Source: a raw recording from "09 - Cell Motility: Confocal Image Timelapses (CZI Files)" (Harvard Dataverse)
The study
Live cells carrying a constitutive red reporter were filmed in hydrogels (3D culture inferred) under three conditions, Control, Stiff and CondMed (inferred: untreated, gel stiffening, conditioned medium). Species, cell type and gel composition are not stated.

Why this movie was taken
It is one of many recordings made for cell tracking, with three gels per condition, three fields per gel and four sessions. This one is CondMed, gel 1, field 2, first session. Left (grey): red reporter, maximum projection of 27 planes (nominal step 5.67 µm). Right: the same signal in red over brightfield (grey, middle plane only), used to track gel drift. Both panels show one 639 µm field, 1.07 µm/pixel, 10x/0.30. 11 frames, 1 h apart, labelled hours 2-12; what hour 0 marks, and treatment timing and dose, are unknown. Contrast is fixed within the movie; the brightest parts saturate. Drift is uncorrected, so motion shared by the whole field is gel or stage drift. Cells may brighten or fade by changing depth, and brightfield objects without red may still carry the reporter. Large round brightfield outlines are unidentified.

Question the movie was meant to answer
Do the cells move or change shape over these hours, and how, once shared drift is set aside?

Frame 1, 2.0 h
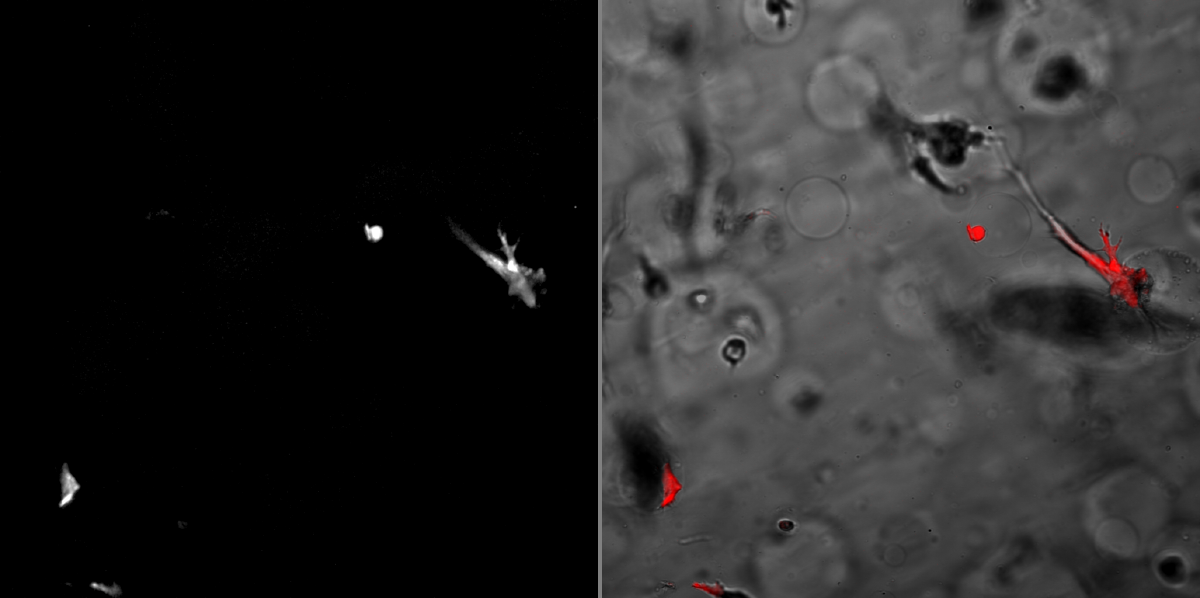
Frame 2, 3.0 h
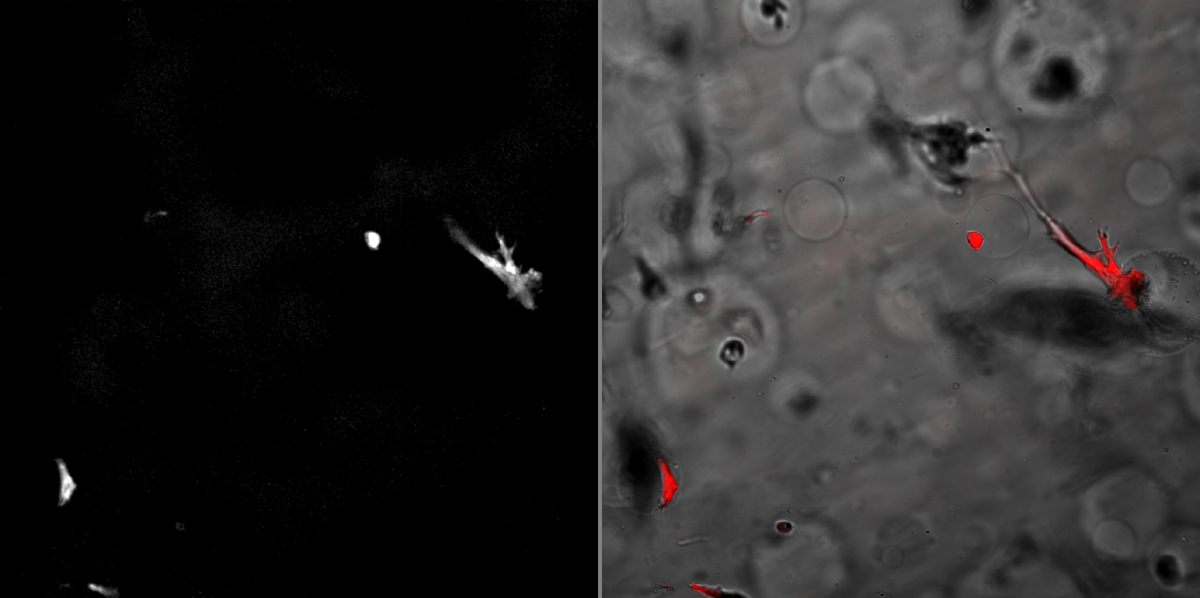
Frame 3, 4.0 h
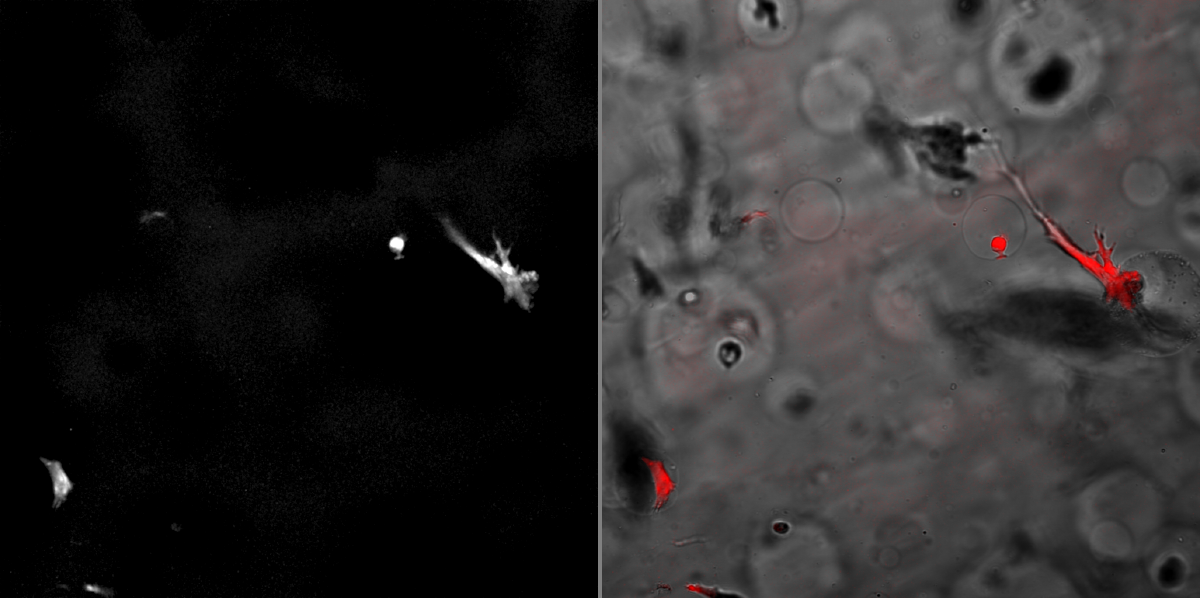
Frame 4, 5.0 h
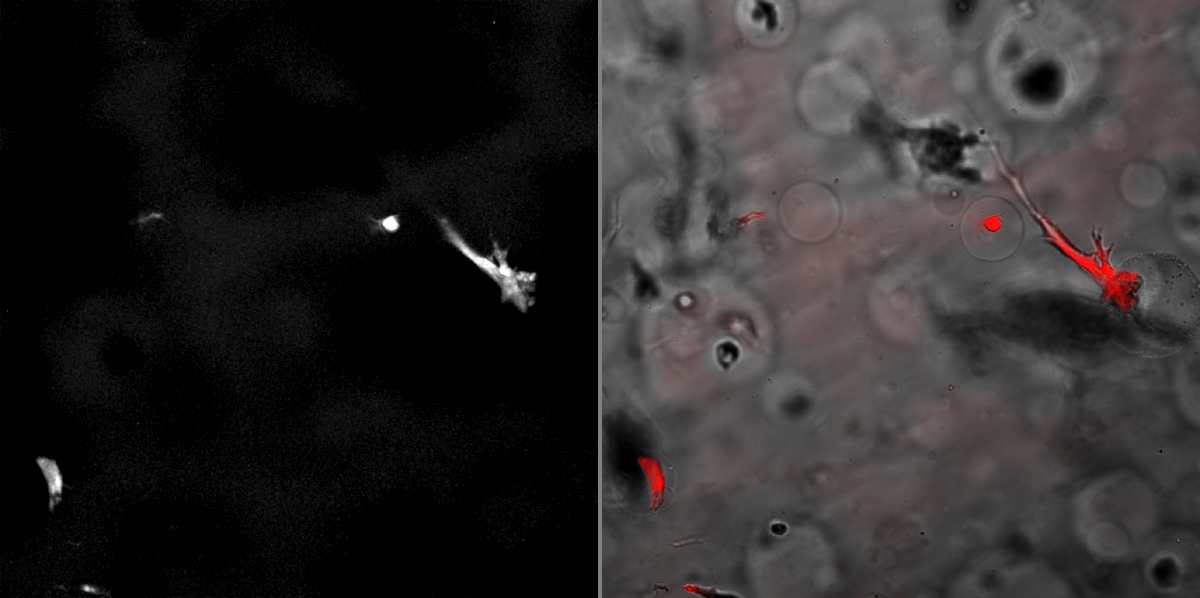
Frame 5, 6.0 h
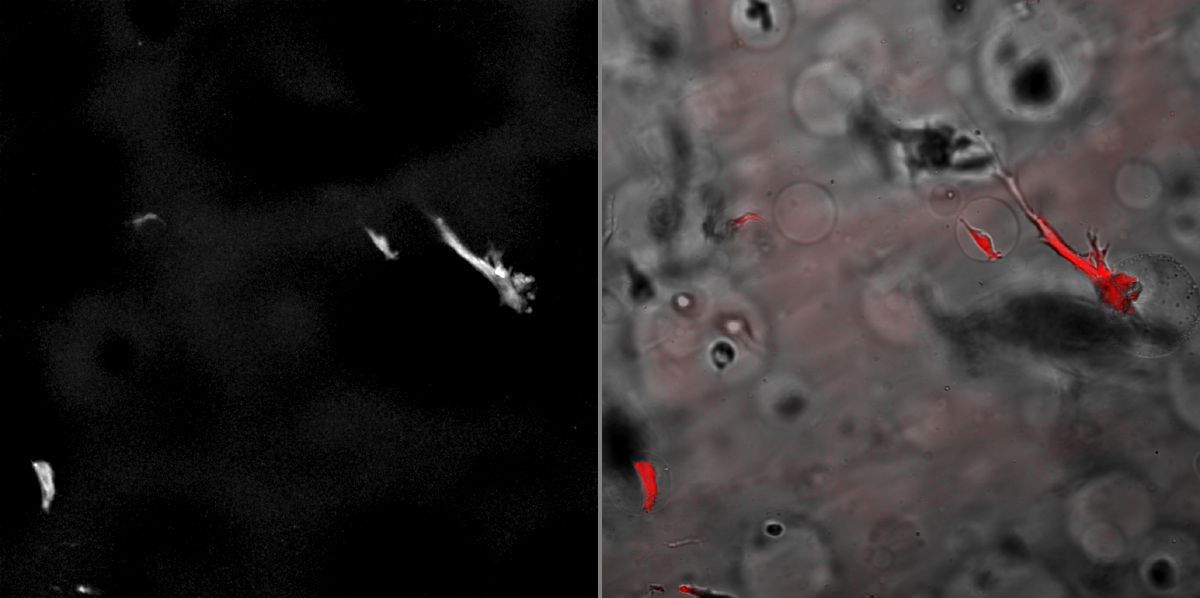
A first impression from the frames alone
The reporter-filled zone travels about 100 µm along a process that stays in place. In the frames, the lit zone reaches farther toward the dark mass at most hours while the fan and forked side branch darken. The brightfield process keeps its course and the fan lobes persist. The notes explain this by a tilted cell drifting in depth, supported by matching focus changes. A real alternative is that the cell's cytoplasm or body moves along an existing process or channel and leaves an emptied rear. The advance noted, about 10-15 µm per hour, is a plausible migration speed for mesenchymal cells in general, and a nominally deep stack weakens the drift account. The two could also act together.

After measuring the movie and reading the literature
Moving glow on a cell is probably focus drift
A glow that seems to travel about 100 µm along one long cell over ten hours most likely appears because the gel slowly shifts in depth, since the cell's outline stays in place while its surroundings change focus.

The deciding test, per-plane intensity with a nuclear marker, could not be run: only maximum projections were available. The cause below is therefore inferred.

The observation stands, for one cell. At 2 h the ragged fan, forked branch and near shaft glow; by 12 h the fan is dark and the glow reaches toward the dark mass. In the gel frame the leading edge advances about 104 µm at about 10 µm/h, and the rear darkens from 7 h.

Travel of material along a process is not supported. The brightfield process already spans the path at 2 h. Four of four landmarks stay within 3 px, and the matcher detects imposed creep of 4 px per hour in the three regions tested. Red width is unchanged. Total red nearly doubles and then falls. A fixed pattern under a sliding window fits better than a sliding pattern (0.073 against 0.152).

Focus changes with the glow. With the red overlay undone, the branch blurs as it goes dark and both spikes sharpen as the glow approaches. Of nine objects off the cell, five blur by over 40%, two sharpen and two show no clear trend; some may be cells. In the same gel's other field, two more cells darken progressively with their bodies in place while others light up. Across movies, 11 of 12 red objects in the Gel1 fields lose over half their area, against 2 of 5 in the other CondMed gel and 4 of 22 in Control and Stiff.

Several measurements do not fit neatly. In a focus-stable Control gel the red tip of a long cell recedes about 46 µm while its process remains visible, and a second Control cell loses area. Two other gels change in brightfield without such a sweep. The small cell in the sphere loses red while fairly sharp in brightfield. The nominal 147 µm stack requires an effective window that is thinner or offset. These lower my confidence in axial drift of a tilted cell to about 90%, and leave room for dimming, shadow or a small real movement.

The projection itself could have produced the finding: it discards depth, so leaving or entering the imaged depth looks like lateral travel. The record warns of uncorrected focus drift. No paper was found. The nearest paper opened, PMC5943362, treats 40 µm focal drift in yeast imaging; nothing biological is left as new. For this cell, tracking the red centroid would report about 78 µm of false movement if the drift account is right. I claim this for this cell, and as likely for two in the sister field, not for the condition.

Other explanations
1. Cytoplasm or body moving along a fixed channel: about 5%. For: steady 10 µm/h advance, and points (a), (c), (d). Against: the BF cell already spans the path at 2 h, 4 of 4 landmarks and red calibre do not change, total red is not conserved (545 to 980 to 408), and the focus shift reaches objects off the cell.
2. Drift plus small real movement: about 20%, not exclusive. Branch and fan matches shift +3 px and fan lobes change outline, far short of 100 µm.
3. Bleaching or reporter loss: about 2% as the whole cause, since other segments and cells brighten at the same hours. Frame-to-frame dimming may explain part of the Control tip loss.
4. Shadowing by dark masses: about 5% as the main cause, more as a contributor. The haze has fixed dark zones, but shadow does not sharpen the spikes.
5. Death or emptying of the fan: about 3%. It is dark and granular late, but already granular at 2 h.
6. An effect of conditioned medium rather than gel position: not separable by condition with these movies, but CondMed Gel2's main cell keeps its red (1366 to 1125) and new cells light up in Gel1.

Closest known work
Nearest: PMC5943362 (opened, passages read), which reports software compensating 40 µm of focal drift over 24 h. Same: large axial drift in long live imaging. Differs: yeast, brightfield, no tilted cell or fluorescence sweep. What is left as new is only this worked example, not a biological finding.
PMC10079262 (opened, passages read): drift correction and a limited imaging window as an artefact in motility statistics. Differs: tracks, not intensity along one cell.
PMC11338266 (opened, passages read): nuclear translocation through hydrogel channels, nearest biology to the rejected reading. Differs: fabricated channels, labelled nuclei.
PMC11355451 (not opened, search result only): lateral stage-drift alignment.

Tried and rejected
Spike sharpening was first measured without removing the red overlay, which overstated it (79.1 and 43.4); corrected values are 53.3 and 32.1.
I first called the off-cell objects "non-cell". The montage does not support that for all, so the claim is withdrawn.
I first said Control long cells keep their lit extent. The edge measurement shows one loses its tip and another loses area, so that is withdrawn.
BF calibre was unreliable because edge halos change with focus. The moving red "shoulder" (s=204 to 185) follows the threshold; the BF shoulder is fixed. The sphere template was pulled by the motile cell. The "left spot" box was misplaced. The small-cell box rises again to 8.1 late, probably from the neighbouring process, so only its fall is used.

